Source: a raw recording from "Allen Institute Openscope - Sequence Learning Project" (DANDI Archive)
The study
Head-fixed mice on a running wheel passively watch three 2 s greyscale natural movie clips (A, B, C) while two-photon microscopy images visual cortical areas. It asks whether neurons come to predict a learned sequence, and whether this is common to several areas. Random-order sessions came before and after training sessions, in which A-B-C repeated for 50 min, followed by 20 min of random order.

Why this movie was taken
It is one excerpt of many, not chosen for its content. Awake female mouse 686385 (167 days, Cux2-CreERT2;Camk2a-tTA;Ai93(TITL-GCaMP6f)), three earlier training sessions on record; posteromedial visual cortex (PM), 275 µm deep, 21 min into the session, repeats 213-223 of 500. GCaMP6f in upper-layer excitatory neurons brightens when a cell fires. Left: fluorescence; right: same field as dF/F against each pixel's median in this clip, black 0% to white +57%. 142 frames over 59.26 s, about 0.42 s apart, each averaging 4 raw frames, which blurs fast events; smoothed, motion-corrected, cropped; 1.21 µm per pixel. Flickering speckle is noise. Steady activity is hidden on the right. Clips run back to back: C at 0.8 s, A 2.8, B 4.8, and so on. Running is 0 cm/s until 45 s, then 3, 10, 14, 1, 20 per 3 s bin.

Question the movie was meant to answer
Which cells change in brightness, when, and does this relate to the clips or to running?

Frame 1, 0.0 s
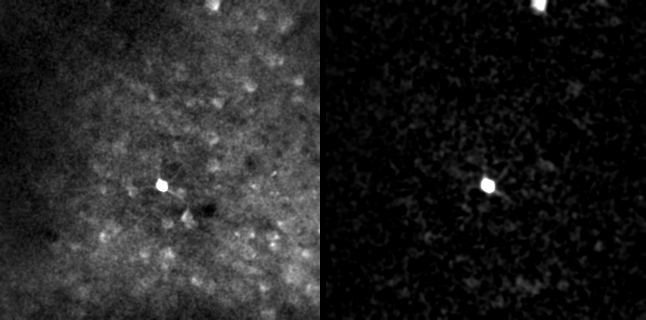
Excitatory pyramidal neurons in the upper layers of PM, a higher visual area, combine input from V1 and other visual areas with local recurrent input and signals about behavioural state. When one fires, calcium enters through voltage-gated channels and GCaMP6f brightens, then fades over some hundreds of milliseconds, so a cell that stays bright must keep firing. After three training sessions the A-B-C order is familiar, and the excerpt tests whether cells fire at a fixed point in each 6 s cycle, follow running, or do neither.

Right now clip B is in its last second, the mouse is still, and the population is sparsely active. Two neurons are far above their own medians: one near the centre of the field and one cut off by the field edge. The central cell's proximal dendrites also rise faintly in dF/F, probably because its spikes propagate back into them and open calcium channels there. Dozens of other somata are visible by resting fluorescence but nearly absent from dF/F, so they are silent or firing at their usual rate; the dark gaps among them are probably blood vessels. One frame cannot tie either active cell to B, since spontaneous bursts would look the same; recurrence in later B clips would support a link.

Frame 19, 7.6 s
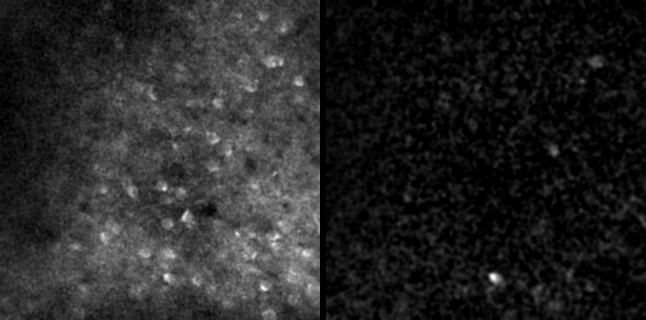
Activity passes between different neurons, each firing briefly while the rest of PM stays near its median. The two initially bright cells have fallen nearly to baseline by 1.3 s, as expected when firing stops and calcium is pumped out and buffered. Two other neurons are bright at 3.8 s, during A, but with different timing. One has been strongly up since A's first frame, after a weaker rise in C, so it probably kept firing for over a second. The other, near a field corner, jumps from its median in one frame, 1.0 s into A. At 5.0 s, just after B begins, no cell stands out, but by 6.3 s a few scattered cells rise moderately together with the diffuse signal between them. Resting somata hold their pattern, so this diffuse rise is more likely activity in dendrites and axons than a focus shift.

Now, in clip C, one neuron stands out and two rise faintly. The mouse is still throughout, so running cannot explain this turnover. At 6.3 s, near the same point in B as before, the central neuron rises only weakly and the edge cell not at all, which weakens a reliable link to that clip. One repeat cannot exclude one, because PM cells probably respond on only some presentations.

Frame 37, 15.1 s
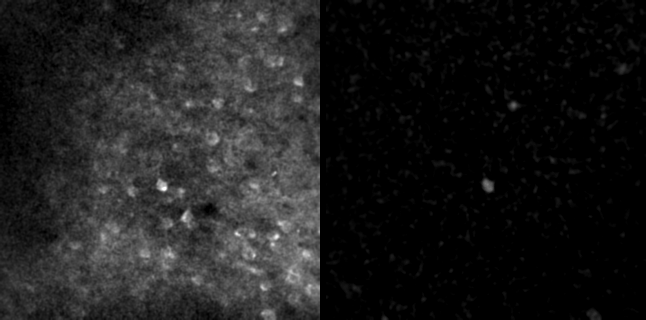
PM stays sparse, but one neuron fires in repeated bursts. The cell that was bright in C is near baseline by 8.8 s, while an edge cell peaks strongly late in C (8.0 s). During A, two somata flare at 9.7 s. One is the corner neuron that jumped at 3.8 s, again about 0.9 s into A and near its median in between, a first hint of clip-locking. The other flares again half a second into B, at 11.3 s, together with a smaller bright structure; a faint line beside that structure suggests a dendrite carrying the same calcium signal. Both have dropped sharply by 12.6 s.

The central neuron, bright at 0.0 s, then climbs to the display ceiling 1.4 s into B (12.2 s), close to its phase at the first frame. It is near baseline by 13.4 s and flares again at 13.9 s, 1.1 s into C, joined there by a second, more distant cell. The trough between means two separate bursts, not one carried across the clip change. A weaker third rise comes just after A begins now. The neuron was only weakly up in the previous B and silent in the previous C, so any preference for B is neither reliable nor exclusive. The mouse is still motionless.

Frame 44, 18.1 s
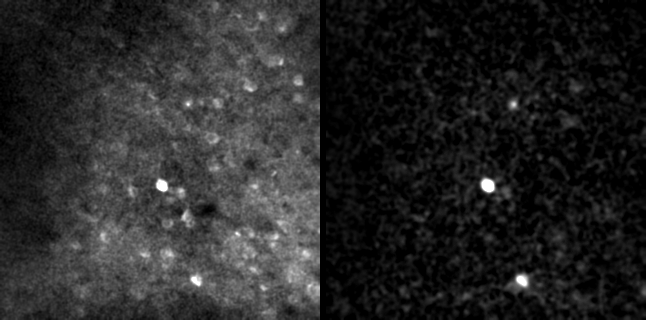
PM falls nearly silent as clip B begins, and then two well-separated neurons fire strongly at almost the same time. The central neuron's brief rise at 15.1 s is largely gone by 15.6 s; a weaker one at 16.0 s does not last. The corner neuron, which flared about 1 s into the two previous A clips, stays near its median through this one, so its response can fail. No soma stands out strongly between 16.8 and 17.7 s. At 18.1 s, 1.3 s into B, the central neuron and one about 120 µm away jump within a single frame, so each probably fired a burst of several spikes.

A smaller soma brightens with them. It was also faintly up alongside the central neuron at 15.1 s, but it flared without it early in the first A, so any shared input is not exclusive. Resting somata keep their pattern, so the diffuse rise is more likely dendritic and axonal activity than a focus shift.

The central neuron has now fired 1.2-1.4 s into B at 0.0, 12.2 and 18.1 s, with only a weak rise at 6.3 s. This timing supports a preferred feature in B, though its burst in C shows it is not exclusive. The mouse is still, so running is not the trigger.

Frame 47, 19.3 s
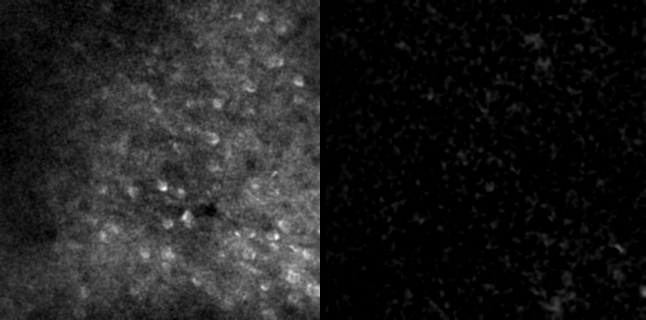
PM returns to near silence as clip B gives way to C, but the two neurons that fired together stop on different schedules. The more distant one falls from a strong flare to a faint signal by 18.5 s, consistent with a single short burst followed by GCaMP6f's fast decay. The central one stays bright at 18.5 s, then collapses by 18.9 s and is barely above its median now. It probably fired longer, although a larger initial calcium load, hidden by the display ceiling, could also explain the difference. So their shared onset need not mean a shared drive.

One other cell rises moderately at 18.5 s and is gone by 18.9 s, as expected of a brief burst. A structure at the field edge stays modestly elevated.

In the previous cycle the central neuron returned to baseline and then fired a separate burst about 1 s into C. Its late-B activity has recurred, but C is only half a second old, so whether that second burst recurs cannot yet be judged.

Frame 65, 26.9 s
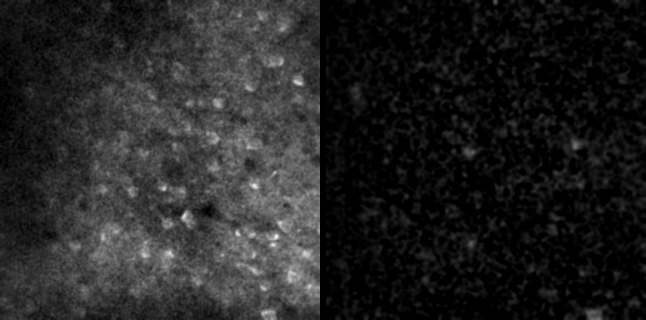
Two neurons repeat their timing here, the central one in B and the corner one in A, while the rest of PM continues its brief, shifting activity. The corner neuron flares strongly at 21.9 s, 1.0 s into A. It did the same at 3.8 and 9.7 s and missed only the third A, so its link to that clip is becoming convincing.

The central neuron does not repeat its burst in C. It is at baseline at 23.1 s, just after B begins, reaches the display ceiling by 24.0 s, 1.1 s into B, and is near its median soon after C starts. This is its fourth strong late-B burst in five clips, probably driven by a preferred feature there. Familiarity or anticipation of C could also contribute, but one fixed order cannot separate these.

A neighbouring soma rises weakly with it, perhaps through shared input, and another neuron begins faintly at 24.4 s and strengthens in C. The cell that fired together with the central one at 18.1 s does not flare at 24.4 s, so their pairing was not reliable. Other brief flares come in C, including a cell close to the central one at 20.2 s.

As A begins now, only faint, scattered signals remain amid a diffuse rise. Resting somata are unchanged, so this is more likely weak activity in many processes than a focus shift. The mouse is still motionless, so none of this follows running.

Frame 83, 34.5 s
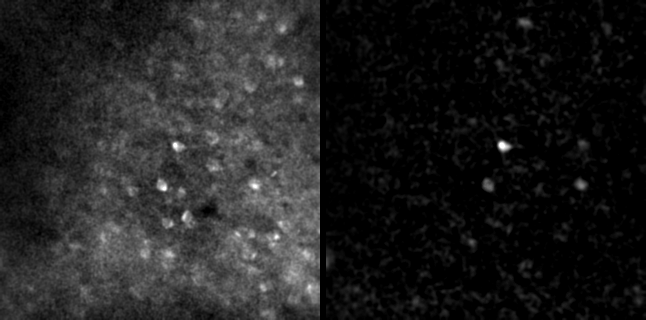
PM switches from a broader burst of firing late in B to near silence in C, and then to different active cells in A. First the corner neuron flares to about the display ceiling at 27.7 s, 0.9 s into A, its fourth response in five A clips. In B one neuron is bright at 29.4 s, falls back, and flares again at 30.3 s, so it probably fired two bursts. By 30.7 s at least four other somata are up, including two neighbours, while an edge cell has already faded. By 31.9 s almost all have returned to baseline.

The central neuron stays at its median throughout this B, so its late-B response failed on this repeat.

Early in A (33.2 s), a neuron at the field edge brightens together with its branching dendrites, probably as spikes propagate back into them; both have faded by now. The corner neuron rises only weakly at 33.6 s, at its usual phase. The central neuron instead fires moderately at 34.0 s, 1.2 s into A, and is declining now. Another neuron about 50 µm from it fires strongly and a third moderately, just before B. The mouse is still motionless, so running drives none of this; one pass cannot distinguish A-driven from spontaneous firing or anticipation of B.

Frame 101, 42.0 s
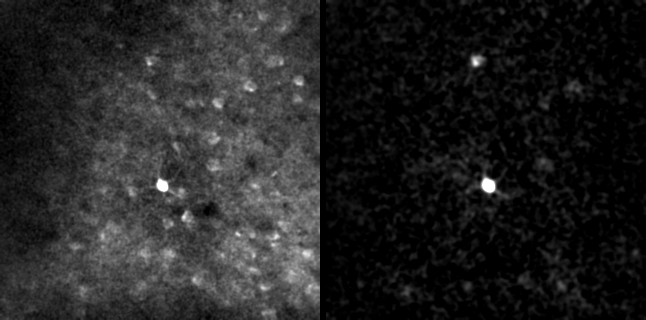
PM keeps switching between small sets of active cells, with a strong group in C and the central neuron's return in B. The central neuron, moderately active late in A, is back at its median by 34.9 s, fires a separate moderate burst 0.9 s into B (35.7 s), and is silent through C. It saturates the display 1.2 s into the next B (42.0 s), with faint processes radiating from its soma, probably dendrites invaded by back-propagating spikes. This is the phase at which it fired in four earlier B clips, so after two cycles without a strong late-B burst its usual response has returned.

In C (37.8-38.2 s) two adjoining neurons rise together, and a soma near the presumed vessel flares at 38.2 s. By 38.7 s one of the pair, a third neuron nearby and the strong late-A neuron of 34.5 s are all bright. The pair then separates: one alone is bright in A (39.5 s), the other alone in B now, so proximity does not force shared timing.

The late-A neuron peaks this time in C and declines through A, which argues against precise locking. The corner neuron does lock: it flares again at 39.9 s, 1.1 s into A, a strong response in five of seven A clips. The mouse remains still, so running explains none of this.

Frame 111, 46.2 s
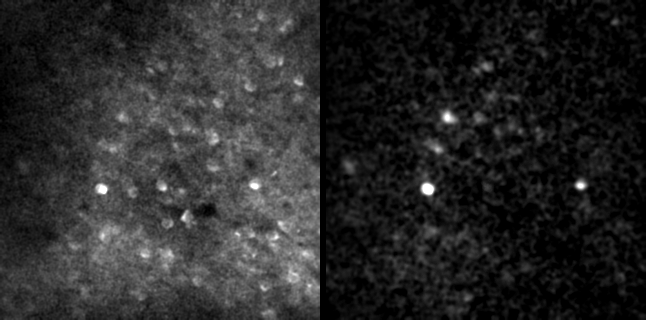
PM moves from near silence early in C to a wider, rapidly changing set of firing cells in A, just as the mouse may be starting to run. The central neuron is low by 43.3 s, saturates again at 43.7 s, 0.9 s into C, and stays high until 45.4 s, well into A. That long second bout shows B is not its only trigger, and it starts before any recorded running.

A neuron near another field corner fires strongly at 45.0 and 45.4 s, together with an upper neuron, the adjoining pair's member active in the previous A. A third joins at 45.4 s, calcium also rising in its processes. All have weakened by 46.2 s, when three other somata are bright and several are weaker. One of those three had already saturated at 43.7 s beside the central neuron, so this is its second bout. The corner neuron that follows A flares again at 45.8 s, 0.9 s into the clip, so movement has not disrupted its timing.

About ten sites are now up at once, against an average of three while the mouse was still, although stillness also brought brief peaks of eight or nine. Average running is only 3 cm/s from 45 to 48 s, without an exact onset. Arousal could be raising excitability, and A may contribute. Resting somata keep their pattern, so brain movement explains little of this.

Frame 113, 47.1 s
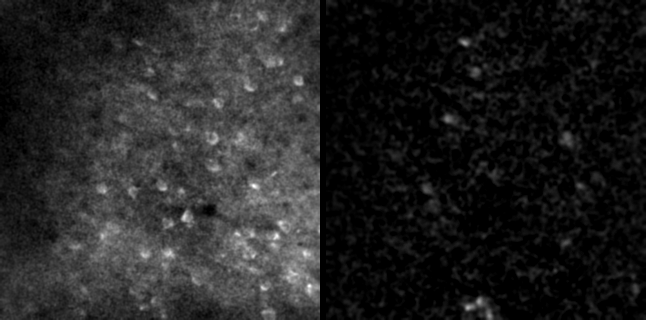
PM's late-A burst ends within about a second, and no strong flare remains 0.3 s into B. The two brightest neurons drop through 46.7 s and are near their medians now, as expected when a burst stops and GCaMP6f fades. A third neuron, up beside them at 46.2 s, declines more slowly, so it probably kept firing a little longer. A neuron near the field corner flares just before B and has fallen steeply one frame later, consistent with a single brief burst.

The diffuse signal between somata is highest at 46.7 s and falls as B begins. Resting somata and processes match their earlier pattern closely in both frames, so brain movement is an unlikely cause. Dendrites and axons active with the late-A burst are a better explanation, and the fading of the somata is probably real.

Running averages only 3 cm/s in this bin. The late-A burst was broader than in earlier A clips, yet PM still quietens at B's onset as it did in most earlier cycles. If arousal is raising excitability, it therefore has not abolished the dependence on the clips. B has barely begun, so a response to it may still be developing.

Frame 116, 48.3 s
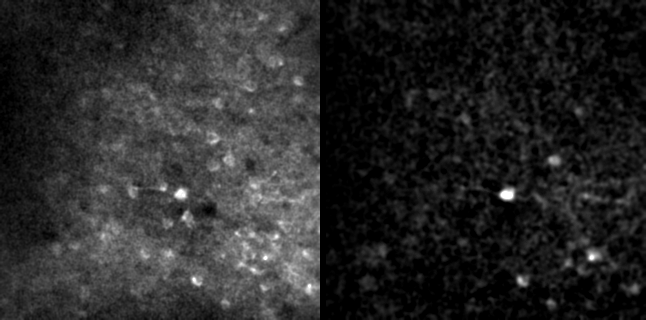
PM recovers from its near-silence at B's onset as a set of neurons fires in turn, so the response left open at 47.1 s does develop. By 47.5 s one lower neuron and an edge cell flare. The lower one has dropped steeply at 47.9 s, when a different neuron about 18 µm away is bright instead. Another neuron climbs to the display ceiling at 47.9 s, then drops, consistent with a brief burst.

Now, 1.5 s into B, a soma beside the presumed vessel jumps to the ceiling. A thin process from it also brightens, probably a dendrite invaded by back-propagating spikes. It is not the neuron that fired late in earlier B clips: that central cell lies about 26 µm away, rose only weakly at 47.5-47.9 s, and is at its median now. So this B has recruited a neighbour while its usual responder nearly failed. Another neuron rises on the same side as the edge cell, which is fading.

About twelve sites are up, more than at any time while the mouse was still. Faster running (10 cm/s average from 48 s) may begin about now, but several of these flares precede it. A slight change among resting somata suggests some focus shift, which could exaggerate weaker rises.

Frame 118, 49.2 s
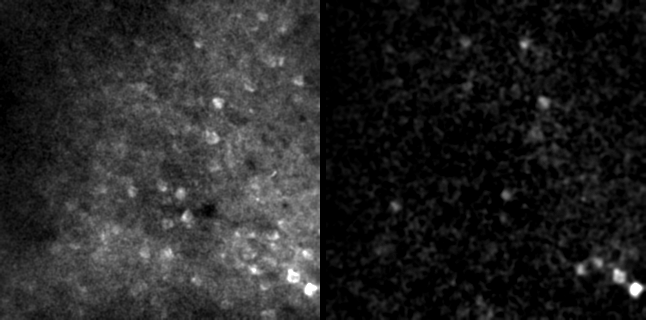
PM hands activity from the late-B cells to a cluster of neighbouring neurons near the field corner as C begins. The soma beside the presumed vessel steps down from the display ceiling through 48.8 s and is faint now, consistent with a short burst ending and GCaMP6f decaying. The lower neuron and the one that rose at 48.3 s also fade.

Meanwhile the edge cell, apparently the one fading at 48.3 s, rises again at 48.8 s and saturates now, so it probably fired a second, stronger bout. An adjoining soma flares with it, and two weaker neighbours are also up, one since 48.8 s. Shared local input could explain the grouping, although the onsets are staggered. A few scattered upper neurons also rise moderately.

C's onset and faster running (10 cm/s average) coincide here, so neither can be credited for the cluster. More sites are up than was usual while the mouse was still, yet most cells stay near their medians, so any effect of arousal is selective rather than uniform. Resting somata have regained their usual pattern, so focus shift is unlikely to explain these rises.

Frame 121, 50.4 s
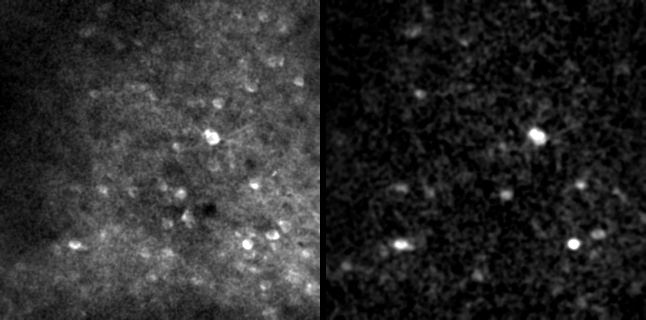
PM moves from the corner cluster to a new, scattered set of firing neurons in the second half of C, the broadest recruitment so far. The cluster's inner members drop by 49.6 s. The saturated edge cell declines more slowly and is near its median now, so it probably fired longest.

The soma beside the presumed vessel that flared at 48.3 s jumps from faint to the display ceiling at 50.0 s and has roughly halved now. This second burst, 1.2 s into C, means its late-B firing is not exclusive. Two adjacent neurons in a far corner rise together at 50.0 s, then one fades while the other strengthens, so any shared input does not fix their duration.

Now, 1.6 s into C, a neuron saturates about 80 µm from the central one, calcium also rising in its dendrites. It is a different cell from the central neuron, which was active in the previous C and is silent in this one, so late C has not re-recruited the same cell. Another soma saturates too.

About eighteen sites are up at once, roughly twice the most seen while the mouse was still. Running (10 cm/s average) or the arousal that accompanies it could be raising gain, although recruitment remains selective. A slight focus change may add to the weakest rises but not to saturated flares.

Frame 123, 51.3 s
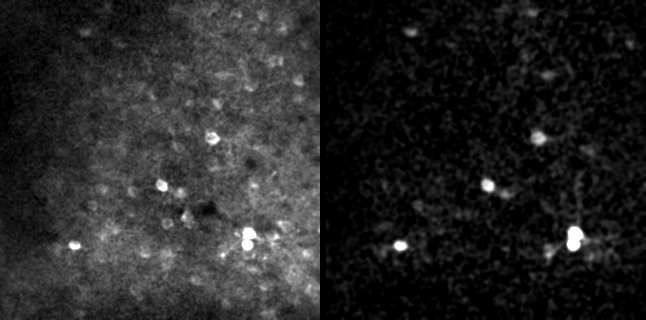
PM carries some firing across the change from C to A, then adds new cells half a second into A. The strongest recruit touches the lower neuron that was already saturated at 50.4 s. That neuron stays at the display ceiling throughout, so it probably kept firing, while its partner jumps only at 51.3 s. Thin processes rising around the pair are probably dendrites invaded by back-propagating spikes, though they cannot be assigned to either cell. The central neuron, silent at 50.9 s, also flares close to the ceiling, beside a neighbour that stays only faintly up. It is the cell that usually fires late in B, so here it responds early in A.

The late-C neuron drops as A begins, then partly recovers, which suggests renewed firing. The far-corner neuron that strengthened at 50.4 s is now at the ceiling, so it too spans the clip change. An upper neuron peaks at A's first frame and fades by 51.3 s, a brief burst too early to credit confidently to A.

A's visual input could drive the new flares, but running also averages faster from 51 s (14 cm/s). Recruitment is still well above that during stillness, yet most cells stay near their medians, so any running effect remains selective. Resting somata match their usual pattern, so focus shift does not explain these flares.

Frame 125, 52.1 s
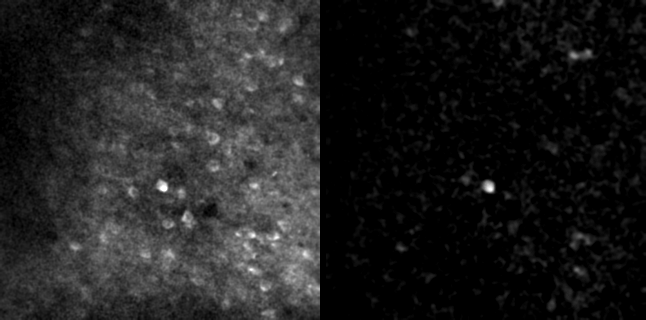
PM falls from several strongly active cells to almost one as A proceeds, although the running bin is faster (14 cm/s average). The adjoining pair drops by 51.7 s and is near its median now. The partner recruited at 51.3 s dims more than the longer-active cell, so it probably fired only a brief burst, though display saturation hides their starting levels. The far-corner neuron and the late-C neuron also fade, while a cell next to the latter flares only at 51.7 s.

The central neuron instead strengthens at 51.7 s and remains bright now, 1.3 s into A. It probably kept firing, since one early burst would not explain that second rise. Its faint neighbour fades. The corner neuron that follows A flares moderately at 51.7 s, 0.8 s into the clip, and is back near its median now. It has responded at this phase in seven of nine A clips, with and without running.

The abrupt quiet shows that running does not simply hold the population active, but it does not exclude a higher gain: this clip had already recruited two to four times as many sites as the A clips during stillness. A slight change in resting somata suggests some focus shift that may exaggerate the last fading.

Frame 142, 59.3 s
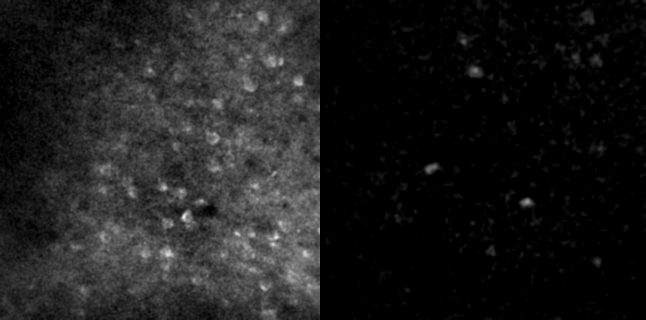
PM keeps passing activity among mostly different sets of neurons, but two cells repeat their timing in A. The corner neuron flares at 57.6-58.0 s, peaking 1.1 s into A. It has now fired 0.8-1.1 s into eight of ten A clips and never strongly in B or C, the clearest clip-locked response here. The central neuron, dark by 53.4 s, fires again from 57.2 s and peaks at 57.6 s, 0.7 s into A, close to its phase in the previous A. It rises only weakly in the B between, so its preference has moved away from the late-B firing that dominated earlier, perhaps with behavioural state. Neither sequence prediction nor simple visual drive is isolated.

Three upper neurons are bright 0.5 s into B (53.4 s). About fifteen sites are up by 53.8 s, and a different scattered group follows at 54.6 s. Only an edge cell is strong 0.7 s into C, and a lower group is up at C's end. A neuron bordering the vessel saturates at 58.0 s and is still moderately raised now, so it probably kept firing or fired again.

Running speed does not set the number of active cells: PM is both active and nearly silent within the 1 cm/s bin, and only weakly active now in the 20 cm/s bin. Still, since 45 s two to three times as many sites have been up per frame, on average, as during stillness. A small lasting change in resting somata suggests slight focus shift, too small to explain the strong flares.

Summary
Upper-layer PM neurons integrate visual, recurrent and behavioural-state input. Each burst of spikes admits calcium and brightens GCaMP6f, which fades within about a second unless firing continues. Throughout, PM fired sparsely: a few somata flared while most stayed near their medians, and the active set kept changing. Two neurons recurred. A corner neuron flared 0.8-1.1 s into eight of ten A clips (3.8, 9.7, 21.9, 27.7, 39.9, 45.8, 51.7, 58.0 s) and never strongly in B or C. One central neuron fired 1.1-1.4 s into five B clips (0.0, 12.2, 18.1, 24.0, 42.0 s), but was weak or silent there in the others and also fired in C (13.9, 43.7 s) and A (34.0, 51.7, 57.6 s). After running was recorded from 45 s, firing stayed selective but broader: on average seven sites were up per frame instead of three, with eighteen at 50.4 s and near-silence at 52.1 s. The movie ends with a few weakly active cells at 59.3 s.

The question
Which cells change, and when, is clear for strong flares. Activity does relate to the clips: the corner neuron is locked to A, and 78 of 158 active sites varied consistently with the 6 s cycle, against one to five when the same test used wrong periods. Individual responses still fail often, as with the central neuron. A fixed order alone cannot separate visual drive from prediction. However, in a random-order recording of this mouse ten days earlier, before training, the matching site flared in 9 of 11 B clips and 0 of 19 other presentations. If it is the same cell, B itself drives it without a learned sequence. Running is not needed, since cells flared through 45 s of stillness. Recruitment rose when movement began, but did not scale with speed: it peaked in the 10 cm/s bin and was lowest in the 20 cm/s bin. A rise around movement onset also occurs in this mouse's previous training recording. These are single short episodes, so arousal or chance remain possible. In a large survey, faster running was often accompanied by lower average activity in PM, with individual cells of both signs (PMC8967903).

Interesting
1. Neighbouring neurons sometimes fire together but part ways: an adjoining pair rose at 37.8-38.2 s, then alternated (39.5, 42.0 s), and the corner cluster had staggered onsets (48.8-49.2 s). This could reflect shared input with different tuning or inhibition. The pattern is fairly sure, the cause unknown. Test noise correlations against distance over all repeats, then synaptic connections by paired recording.

2. The central neuron's preferred moment changes, from late B in most early cycles to the first half of A in the last two, when the mouse had begun to move. State-dependent gain on several inputs could do this. Low to moderate confidence: it also fired moderately in A during stillness (34.0 s). Test by comparing its B and A responses in still and running repeats across the session.

3. PM was quiet early in B and busier later: in all nine complete B clips more sites were up after 1 s than in the first 0.85 s (on average six against two). The diffuse signal also tends to be higher from late B into C and lower early in A, here and in the previous training recording, so focus shift is an unlikely cause; dendrites and axons probably contribute. Clip content or adaptation could explain the rhythm. Fairly sure for the timing, unknown for the cause. Test by averaging all repeats and comparing random order.

